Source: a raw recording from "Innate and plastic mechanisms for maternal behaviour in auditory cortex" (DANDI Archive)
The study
Isolated mouse pups emit ultrasonic distress calls, and virgin females can learn to retrieve them while co-housed with a mother and litter. The authors imaged calcium in excitatory or inhibitory neurons of female auditory cortex during pure tones, recorded pup calls and tempo-morphed calls, to ask how much call sensitivity is innate and how experience and oxytocin shape it.

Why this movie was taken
It is one of many recordings across cells, sounds and co-housing stages, not chosen for what it shows. It is a baseline session of mouse NV33 (C57BL/6), a pup-naive virgin, before co-housing. Prototypical calls (most common interval between syllables; session label lists 71b, j6a, 61f) were played; sound times are not stored. In vivo two-photon imaging of a calcium indicator (type not recorded) in inhibitory neurons; cells brighten as calcium rises with firing. One grey panel, 230 frames, about 0.26 s apart, 0 to 58.62 s, cut from raw frames 375-608 of 1220. Running mean of 5 frames (1.3 s) blurs fast changes; 1.1 px smoothing; fixed contrast. No motion or bleaching correction; fine flicker is photon noise. Scale not recorded; the view may be rotated or mirrored.

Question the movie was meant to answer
Do inhibitory neurons in a pup-naive female change in brightness while prototypical calls are played, and if so which cells, when and how similarly?

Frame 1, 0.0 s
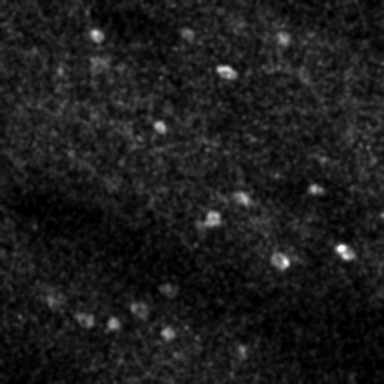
The inhibitory neurons of this female's auditory cortex are the minority of cells that restrain and time their excitatory neighbours. In other work, sound-driven input from thalamus and from local excitatory neurons recruits them, and their GABA release then limits how strongly and how long the cortex responds. When they spike, calcium enters through voltage-gated channels and the indicator brightens, with a slow decay that outlasts the spikes. The experiment asks whether pup calls with the most common syllable interval already engage these cells before the female has any experience with pups.

About eighteen cell bodies stand out, scattered sparsely as expected for interneurons. Several, including the round cell in the lower right half, have a dimmer centre, which fits indicator filling the cytoplasm but not the nucleus and suggests healthy cells. The faint haze between them is probably dendrites and axons plus out-of-focus label, and the darker band crossing the tissue may lie under a surface blood vessel.

The cells differ widely in brightness, but one frame cannot separate firing from indicator expression or depth. This frame is therefore only a reference: a call response would be a cell rising above its own level here, and sound times are unknown.

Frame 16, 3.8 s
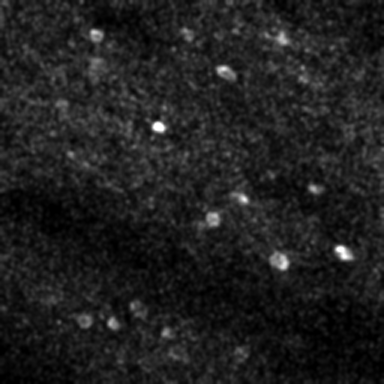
One small, compact interneuron in the upper left half has probably entered a period of raised firing. Its cell body brightens within the first 1.3 s, dips slightly to about 2.3 s, then climbs to nearly twice its starting level by 3.8 s. A rise in steps over seconds fits repeated spiking, with calcium building up because each new entry arrives before the last is cleared; the averaging hides individual bursts.

Several other cells join the later step more weakly. From 2.6 to 3.8 s the irregular cell at the upper right, the cell above the central round one and one of three neighbours below the dark band gain roughly 40 to 60%, and the elongated cell near the right edge about a quarter. The elongated cell in the upper middle ends slightly dimmer than it began and the central round cell stays about level, so this is not a uniform gain. Coincident rises in separate cells could mean shared input, from calls or a change in arousal.

Focus is a real alternative. Several faint cells below the dark band fade within the first 1.5 s, one almost completely, and some cell outlines change. The compact cell's rise is therefore the best evidence of firing here, and recruitment of the others is less certain.

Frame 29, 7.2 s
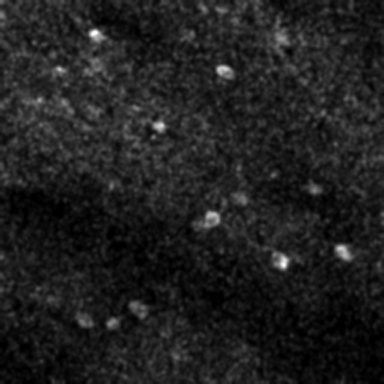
The compact interneuron has probably left its period of raised firing. Its cell body stays near peak until about 4.9 s, drops clearly by 5.6 s and is dimmer still at 7.2 s. Once spiking slows, calcium pumps and exchangers clear the cell faster than new entry refills it, and the indicator follows with a lag, so firing probably fell before the brightness did.

The cells that rose with it fall too. The irregular cell at the upper right and the cell above the central round one reach their own maxima around 4.6 to 4.9 s and lose about half their brightness by 7.2 s, while the right-edge cell holds until about 5.9 s and then loses nearly a third. A shared input that ends would produce this, but so would the tissue leaving focus.

The imaged plane is probably shifting, because over the same interval a small cell below the dark band vanishes, the central cell shows a clearer ring, and new faint spots appear at the upper left from about 6.5 s. The topmost left cell brightens from about 6.1 s as the others fade. It may be firing, but its outline tightens, so focus could contribute. A weak shared component is therefore visible, but its cause is not.

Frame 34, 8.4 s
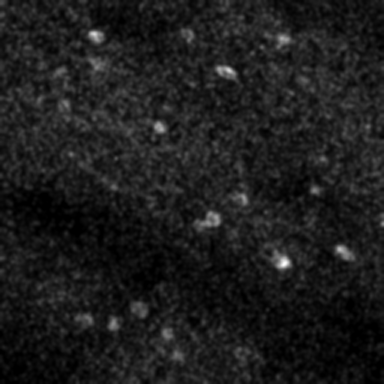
The imaged plane is probably drifting back toward its earlier depth, so most of this interval reports tissue movement rather than firing. The small cell below the dark band reappears by about 8.2 s, the irregular cell at the upper right tightens, and the faint elongated neighbour touching the central round cell separates more clearly. Over the same second the faint spots at the upper left fade. Breathing or a change in the animal's posture could move cortex this way.

The return is not complete for every cell. The right-edge cell sinks to about half of its brightness of two seconds earlier by 7.9 s and has only begun to recover at 8.4 s, and the cell above the central round one is near its lowest at the same time. Reduced firing is possible, but their joint minimum during the shift fits focus as well.

The compact interneuron stays dim although former neighbours are back, which favours a real fall in calcium after its earlier firing. The topmost left cell dims and broadens again, so its earlier brightening was probably largely focus. The round cell in the lower right half becomes brightest on one side from about 7.9 s and loses its clear ring; firing is possible, but a different slice through the cell would look similar.

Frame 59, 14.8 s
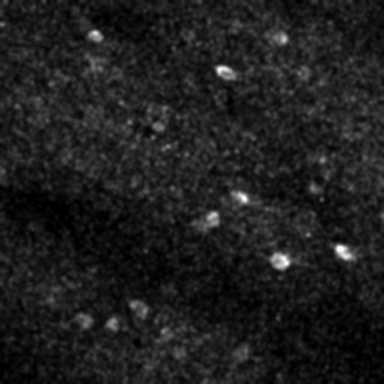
About half of the inhibitory neurons brighten over these six seconds, in steps that only partly coincide. The right-edge cell recovers by 9.5 s, but only to about the level it had in the first six seconds, so this is a return rather than a new peak. The elongated cell in the upper middle gains about 40 to 50%, mostly in one step between 10.2 and 11.3 s, and holds it. The cell above the central round one flickers early, then becomes clearly brighter between about 12 and 13 s. The round cell in the lower right half climbs by more than half between 10 and 14.6 s. Elevation lasting seconds fits repeated spiking that keeps calcium entering as fast as it is cleared, and calls or a change in arousal could recruit cells at different strengths.

The three neighbours below the dark band brighten as well, the smallest by about 60% at 12.8 to 13.6 s. The topmost left cell instead loses about a third by 12.5 s, so a uniform gain in signal is unlikely.

Tissue movement still contributes. The lower-right round cell regains its ring at 9.5 s and later fills in, several faint cells flare together near 12 to 12.8 s, and the dim cell at the top almost disappears. The compact interneuron fades to a low level by 11 s apart from a small, brief rise at the same moment, so its low brightness may not report calcium alone.

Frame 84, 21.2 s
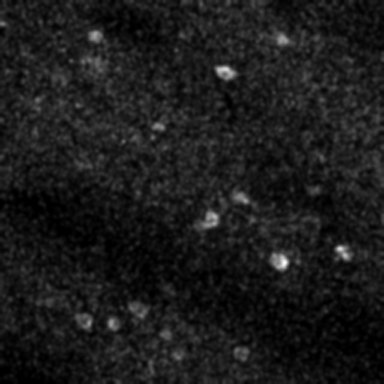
The interneurons that had raised their firing are probably quieting, first separately and then partly together. The cell above the central round one stays high until about 16 to 17 s, then fades and is low by 19.2 s, while its neighbours stay bright. Pumps and exchangers clear calcium once spiking slows, so this early, solitary fall suggests that its own firing ended.

The compact interneuron brightens again meanwhile. After a slight rise near 17.4 s, its cell body roughly doubles between 18.7 and 19.7 s and is back to a low level by 21.2 s, which fits a short bout of spikes followed by clearance.

The last fall is shared. Between about 19.5 and 21.2 s the right-edge cell, the lower-right round cell, the upper-middle cell, the topmost left cell and the compact cell all lose roughly 20 to 50% of their brightness. A common input that ends or a drop in arousal could do this. The three neighbours below the dark band hold roughly level, so bleaching or a uniform loss of signal does not explain it. Focus could, however: by 21.2 s the right-edge cell looks two-lobed, while the upper-middle cell and a faint cell near the bottom show clearer rings. Without sound times, this could be recovery from calls or the end of spontaneous activity.

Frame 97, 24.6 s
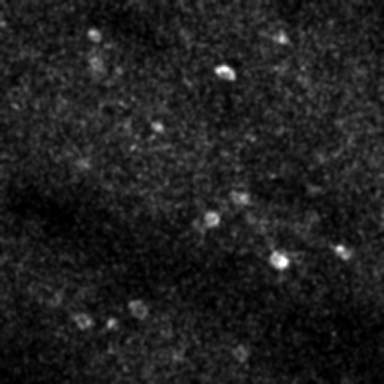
The upper-middle interneuron may be firing more, but a shift in the imaged plane probably accounts for much of this interval. Its cell body brightens mainly between 22.3 and 23.0 s and stays bright to 24.6 s. A sustained rise fits renewed spiking, yet its ring becomes a cap along one edge, as a different slice through the cell would also produce.

The faint cells near the bottom argue for movement: they fade together by about 23.0 s, and only the one with the clear ring partly returns by 24.6 s. The right-edge cell and the cell above the central round one continue their decline to about 23.0–23.6 s, consistent with calcium clearance, then recover slightly with altered outlines.

The small compact interneuron dips around 22.3 s and regains modest brightness by 24.6 s, well short of its early peak, so renewed firing is uncertain. The round cell in the lower right half stays bright. No shared call response appears.

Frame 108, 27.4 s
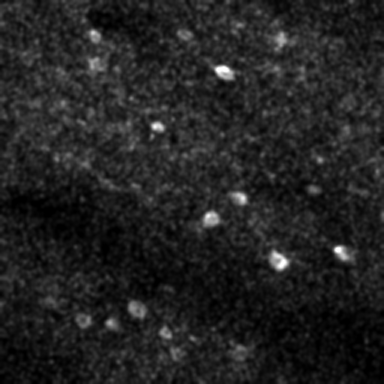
A group of interneurons brightens almost together, through shared drive, tissue movement or both. From 24.6 s the right-edge cell gains about 80% to a peak near 25.8 s and then eases, mostly in one lobe. The cell above the central round one gains about half by 25.8 s and holds. The upper-middle cell gains about 30% by 26.1 s, its brightest so far, and the lower-right round cell peaks over the same second. The rises overlap within about a second, which is what common input, from calls or arousal, would look like.

However, the faint cells near the bottom rise on the same schedule, more than doubling by about 26 s, and these cells come and go when outlines change. The upper-middle and lower-right round cells regain darker centres by about 26.4 to 26.9 s while still bright, so a filled-in slice alone does not explain their gain. By 27.4 s the dim cell at the top returns and a thin process, probably a neurite, comes into view. Tissue moving through focus is therefore certain, and firing beneath it only moderately supported.

The compact interneuron stays out of this group: it fades slightly until about 26.4 s, then brightens late, together with the return of the dim top cell. Renewed firing is possible, but focus could lift both.

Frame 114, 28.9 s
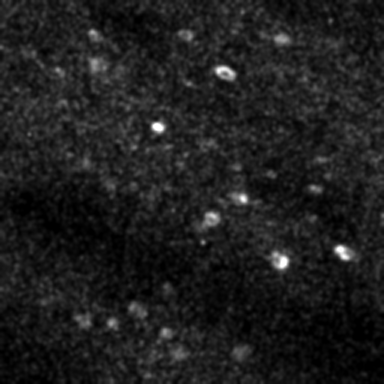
The compact interneuron has probably entered another period of raised firing. Its cell body, already brightening late in the last interval, climbs quickly to about 28.2 s, then stays near its maximum to 28.9 s with little change in outline. The 1.3 s averaging could stretch a short burst into such a ramp, so the number of bursts is unknown. Its return toward its early brightness strengthens the renewed firing left open at 27.4 s, and shows that its long dim period was not permanent loss of signal.

The compact cell is not alone. The dim cell at the top climbs in step with it, peaking near 28 s as a clear ring, and most other cells are bright at the same moment. The dim top cell may be an interneuron firing with the compact one, on shared input from calls or arousal, but both could also be lifted by one change of depth.

The imaged plane is still moving: the neurite breaks up and fades, faint spots return at the upper left, the upper-middle and central round cells open into clearer rings, and the largest neighbour below the dark band dims and blurs. The right-edge cell gains mainly in its second lobe, which fits a different slice as well as firing. The activity is thus partly shared, with its cause unresolved.

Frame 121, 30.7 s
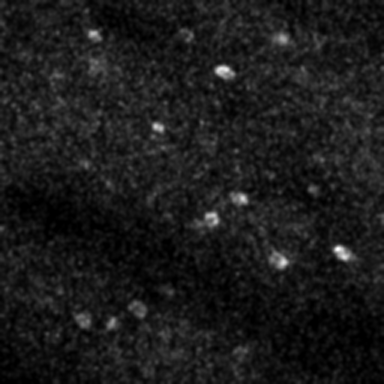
The compact interneuron's period of raised firing has probably ended. Its cell body is still near maximum at 29.2 s, then fades steadily from 29.4 s to about half its peak by 30.7 s. A decline over about 1.5 s fits calcium being pumped out and released from the indicator after spiking slows, although averaging smears its true start. The dim cell at the top holds until about 29.9 s and then fades as well, again close to the compact cell's time course.

The imaged plane is shifting again, so focus may contribute to both falls. The three neighbours below the dark band sharpen into clearer outlines by about 30.2 s, while the faint cells nearer the bottom fade and the upper-middle cell's dark centre fills in. The topmost left cell also tightens and brightens as the compact cell dims, as it did near 6 to 7 s, which hints that depth changes partly link these two cells.

The lower-right round cell loses about 40% and its ring opens, so reduced firing is possible but unproven. The right-edge cell loses only a little, arguing against a shared shut-off.

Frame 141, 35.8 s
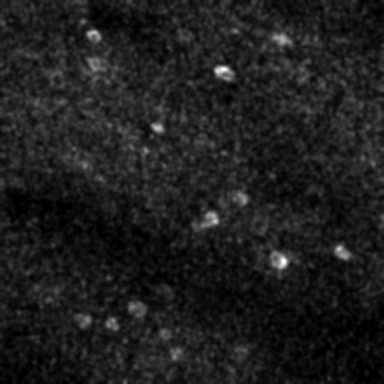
The compact interneuron has probably stayed quiet for several seconds and may only now be firing again. Its cell body keeps fading after its last active period, almost merges with the haze by 34.0 s, then regains a modest brightness mainly between 35.1 and 35.8 s. Slow calcium clearance fits the fall. The dim top cell fades almost completely by about 32 to 34 s as well, so the two again run in parallel. The topmost left cell wavers rather than rising as the compact cell fades, which weakens the earlier hint that depth links those two; the upper-middle cell varies only modestly.

The late recovery is less secure, because faint cells near the bottom reappear with it and the topmost left cell opens into a ring, suggesting another focus shift.

The right-edge cell holds until about 31.5 s, then declines stepwise to near 35.6 s, probably as its firing wanes. The cell above the central round one halves by about 33.3 s and partly returns with a different outline. With several cells low together near 34 to 35 s, a shared lull is possible. The lower-right round cell is an exception: it brightens by about 35 s, mostly on one side, so firing and focus both remain possible.

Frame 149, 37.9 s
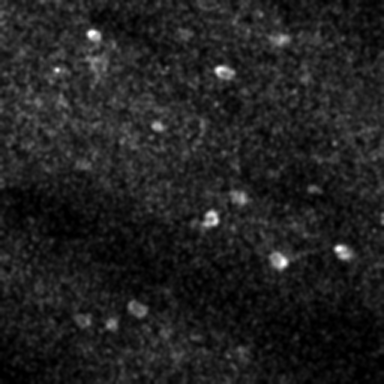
The imaged plane probably shifts again, mainly between 37.1 and 37.6 s, so most of the later change reports tissue movement rather than firing. The faint cells near the bottom and the elongated neighbour of the central round cell fade. Meanwhile a small bright spot appears at the upper left, a faint cell body emerges above the right-edge cell, and a thin process, probably a neurite, shows between that cell and the lower-right round cell. Similar upper-left spots near 7 s and a neurite at 27.4 s suggest that the tissue returns to a similar depth.

The compact interneuron's late recovery was brief: it peaks near 36.1 s and is already fading by 36.6 to 36.9 s, before most of the shift. This favours a short bout of firing followed by calcium clearance, though earlier drift could contribute. The topmost left cell dims, then brightens sharply and loses its ring as the spot appears, so focus is the likelier cause. The right-edge cell's gain is similarly ambiguous. The upper-middle cell stays bright, and no shared call response appears.

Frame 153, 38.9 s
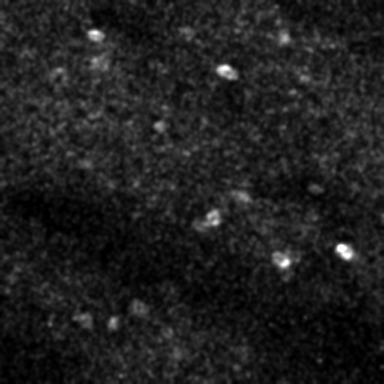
The right-edge interneuron may be raising its firing while the imaged plane drifts partway back. Its cell body brightens over the second, with the second lobe catching up mainly between 38.7 and 38.9 s. A rise in both lobes, while the nearby lower-right round cell dims, fits calcium entry in this cell better than a general gain in signal. Focus could still contribute, since its lobes have changed with depth before.

The drift shows in structures that change together. The neurite fades by about 38.4 s as the elongated neighbour of the central round cell returns, and the upper-left spot dissolves by 38.9 s. The return is only partial, because the faint bottom cells stay dim and the faint body above the right-edge cell persists. The lower-right round cell's clearer dark centre therefore points to a different slice rather than reduced firing alone.

The compact interneuron dims further, consistent with continued calcium clearance. No shared call response appears.

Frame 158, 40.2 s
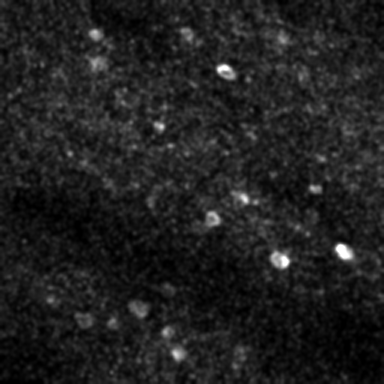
The imaged plane is probably shifting again, so most changes over this second report tissue movement rather than firing. The faint cells near the bottom return from 39.2 s and are distinct by 39.7 s, while the elongated neighbour of the central round cell fades into haze. The upper-middle cell opens into a clear ring, the dim cell at the top returns and the topmost left cell dims. Such opposite changes in separate cells fit a different slice better than shared excitation or inhibition.

The right-edge interneuron climbs further to about 39.9 s, its brightest yet, as its two lobes merge into one filled body. Persistence through the shift modestly supports continued firing, but the merged outline also shows a new slice, and near-maximal display brightness could hide further calcium changes.

The lower-right round cell gains about a third, and the cell above the central round one about half, mainly at one end by 39.9 to 40.2 s. Firing is possible, but a small spot appears beside the latter at 39.7 s, so focus could contribute. The compact interneuron gains about a third, far short of its earlier peaks although the dim top cell is nearly as bright as it was then. That is the clearest sign so far that these two cells can part company.

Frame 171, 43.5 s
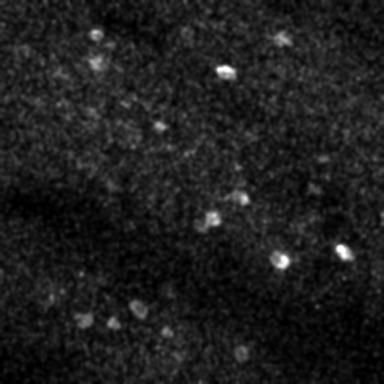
The interneurons first fade and then brighten again together, while the imaged plane drifts back. Until about 41.2 s the changes mostly undo the last shift: the brighter bottom cell fades and is nearly gone by 42.5 s, the dim cell at the top fades, and the compact and upper-middle cells dim. The elongated neighbour of the central round cell is back by about 42.0 s.

From about 41.5 to 43 s a mixed group rises. The upper-middle cell, low near 41.0 s, gains about 60% by 42.7 s and its dark centre fills in; the central round cell gains about half; the lower-right round cell, the irregular upper-right cell, a small bottom cell and one neighbour below the dark band rise with them. A near-synchronous gain in cells this far apart could mean common input, from calls or arousal. It could equally be depth, because a thin process, probably a neurite, crosses below the compact interneuron from 42.0 to 43.0 s and is then lost, and rings have filled before when depth changed.

The right-edge cell stays bright while splitting into two lobes and partly merging again, which remains compatible with sustained firing. The compact interneuron is lowest near 41.7 s and recovers only weakly, so no new active period is clear in it.

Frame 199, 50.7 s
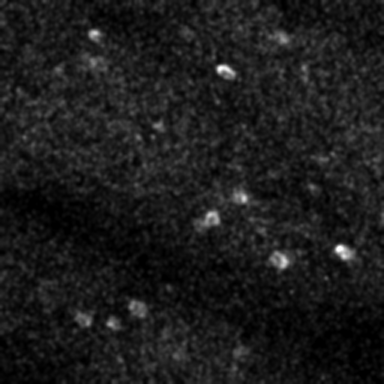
The compact interneuron has probably fired two bouts close together. Its cell body is low near 45.3 s, rises to a moderate peak at about 46.3 s, dips by 47.1 s, then roughly doubles to a much higher peak at 48.4 to 48.6 s. It is clearly dimmer by 49.4 s and has almost sunk into the haze by 50.7 s. Two rises, each followed by a decline over a second or so, fit two bursts of spikes with calcium cleared after each.

The dim cell at the top follows both bouts: it brightens near 46 s, weakens near 47 s, brightens again near 48.2 s and then fades. The faint cell below the topmost left one also peaks near 48.4 s. These cells may share an input, so the bouts are not clearly solitary. Depth changes lifting all three remain possible, although the compact cell keeps its tight outline and the neighbours below the dark band change little.

The right-edge cell does the reverse, being dimmest around the compact cell's main peak and partly recovering by 50.7 s, so whatever is shared does not reach every cell. The lower-right round cell ends dimmer with an opened ring, and the small bottom cell has nearly vanished by 44.8 s; both changes could be depth. Calls exciting a few cells cannot be excluded.

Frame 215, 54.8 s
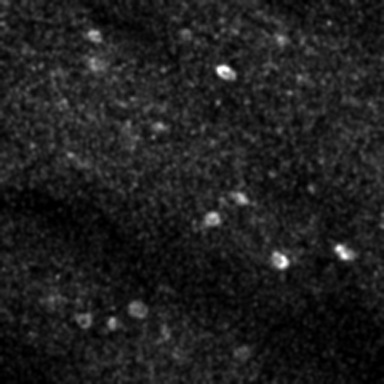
The lower-right round interneuron has probably raised its firing, and several neighbours brighten with it. Its cell body, dim and open-ringed at 50.7 s, starts up after about 51.5 s, brightens mainly between 51.7 and 53.2 s to about half above its starting level, and is still raised at 54.8 s. A rise held for over a second fits repeated spiking that keeps calcium entering. Its rim is still much brighter once a darker centre shows again, so a filled-in slice alone explains the gain poorly. A thin process, probably a neurite, appears beside it near 52.0 to 52.7 s, so focus may contribute.

The right-edge cell dims first, reaching its lowest around 52.0 s, then brightens by about 60% to 53.7 s while the lower-right round cell is completing its own rise. The upper-middle cell and the cell above the central round one also climb over 52.2 to 53.7 s. These overlapping gains fit shared input or tissue returning to focus, rather than neighbours taking turns. The compact interneuron stays faint, with no new bout.

The central round cell brightens briefly near 51.2 s and fades by 52.5 s. By 54.0 to 54.8 s the elongated neighbour of the central round cell fades, while the dim top cell and a small bottom cell partly return, so the plane shifts again.

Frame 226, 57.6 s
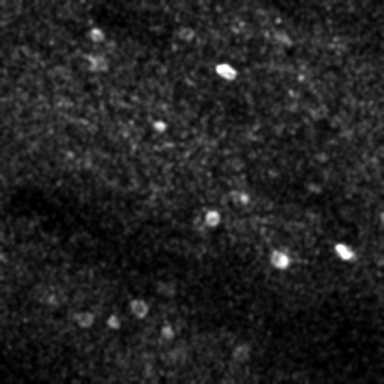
The compact interneuron has probably begun another bout of firing. Its cell body stays modest through 57.1 s, then brightens sharply by 57.6 s while keeping its small, tight outline. Such an abrupt rise after a quiet stretch resembles its earlier bouts and fits a burst of spikes bringing calcium in faster than it is cleared; its peak and decay are not yet visible.

Other cells change too. The upper-middle cell, already brighter by 55.5 s, gains further from about 56.8 s and becomes brighter than at any earlier time, about twice its level in the first ten seconds. The right-edge cell brightens from about 55.3 s and its lobes merge, and the lower-right round cell dims near 56.1 s before recovering, brightest on one side. Shared input from calls or arousal could contribute to these late gains, but their starts are staggered.

Depth is also changing: below the dark band one neighbour opens into a ring, another blurs, and a small bottom cell sharpens. The compact cell's jump, however, comes after much of that shift, so firing is better supported there than in the others.

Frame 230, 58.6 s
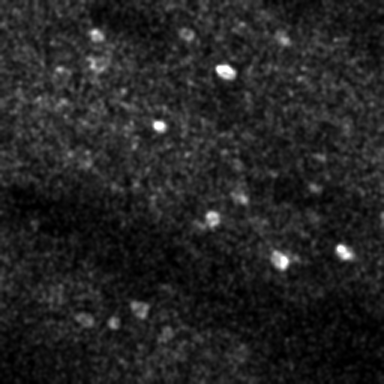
The compact interneuron's new bout of firing has probably reached a high level. Its cell body keeps climbing from 57.6 s to the end at 58.6 s with the same small, tight outline, although its centre reaches the top of the display range. Continued spiking fits best; the recording stops before any fall.

Depth is still changing. The small bottom cell fades, the dim cell at the top sharpens into a ring, a faint ring-like body emerges at the upper left, and one neighbour below the dark band fills in. The dim top cell brightens in step with the compact one, so focus may lift both, or both may be active. The tissue pattern here resembles that near 7.4 and 38 s, when the compact cell was only half as bright and the dim top cell also dimmer. At a similar depth, then, both are brighter now, which favours firing in the compact cell and possibly in its faint partner.

The right-edge cell dims slightly and begins to separate into lobes again, and the upper-middle cell stays at its brightest. Activity over this minute mixes cell-specific bouts with changes shared by several cells; without sound times, a call response can be neither shown nor excluded.

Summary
Auditory cortical inhibitory neurons release GABA that, in other work, limits the strength and duration of sound responses. Here their spiking is inferred from calcium entry that brightens the indicator. In this pup-naive female, activity looked like a mixture of cell-specific bouts and changes shared by several cells. The compact interneuron probably fired in separate bouts, with large peaks near 4.1, 28.5, 48.5 s and at the end, and smaller ones near 19.7, 36.1 and 46.3 s; between them it fell low, as at 21.8, 34 and 50.7 s, consistent with calcium clearance. A dim cell at the top ran in parallel with it for most of the minute. The upper-middle cell roughly doubled, stepping up after 10 s, peaking near 26 and 42.7 s and ending at its brightest. The right-edge cell was bright early, low near 8 s, bright from 9.5 to about 19 s, low near 24 s, and brightest near 40 s. The cell above the central round one held high from about 12.8 to 17 s. The lower-right round cell rose between 51.5 and 53.2 s. The imaged plane shifted repeatedly, notably near 7, 27, 37–43 and 54 s, so many changes of outline and brightness probably report tissue movement.

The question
The movie answers partly. Some inhibitory neurons probably change in calcium, most convincingly the compact cell: near 7.4, 38 and 58.6 s the surrounding tissue looked alike, yet the cell was about twice as bright at the end. The upper-middle, right-edge and lower-right round cells give moderate evidence. Cells were not fully independent. Averaged over eighteen cells, brightness was jointly high near 26–28 and 42.5 s and jointly low near 23 and 35 s, more so than unrelated traces would give. A shared component therefore exists, but it follows the brightness of the whole field, so tissue movement, arousal and common input cannot be separated. Two other pup-naive recordings, one from this mouse, also show shared fluctuation. Cells still differed: when the compact cell peaked at 48.4 s the right-edge cell was dim. Whether any change was caused by calls is not answered, because sound times are missing, the plane drifts, and averaging blurs onsets. One naive baseline session also cannot show what experience or oxytocin alters.

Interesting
1. The compact interneuron and the dim top cell brighten together at 4, 28, 46, 48 and 58 s (correlation 0.75). They may share an input or a subtype; in visual cortex, spontaneous activity is more correlated within interneuron subtypes than between them (PMC9279161). One depth change lifting both is the main alternative, though the pair part near 36 and 40 s. Confidence that they covary is high; that both fire, moderate to low. A calcium-independent marker, then subtype labelling, would test this.

2. The upper-middle cell's slow doubling survives comparison at similar tissue depth (7.4, 38 and 58.6 s), which suggests rising activity. But one neighbour below the dark band and the faint cell beneath the topmost left one also gain while others fade, so slow tissue creep could contribute. Confidence is moderate for the gain, low for its cause. The full recording, with volume imaging, would show whether it continues.

3. Joint rises and falls coincide with focus shifts. In behaving mice axial shifts of several micrometres occur (PMC7318612), and arousal changes interneuron firing by amounts that depend on subtype (PMC9279161), so posture could move the brain and change firing at once. Confidence is high for depth shifts, low for their cause. Sound-aligned and silent trials with pupil and body video would separate calls, arousal and movement.

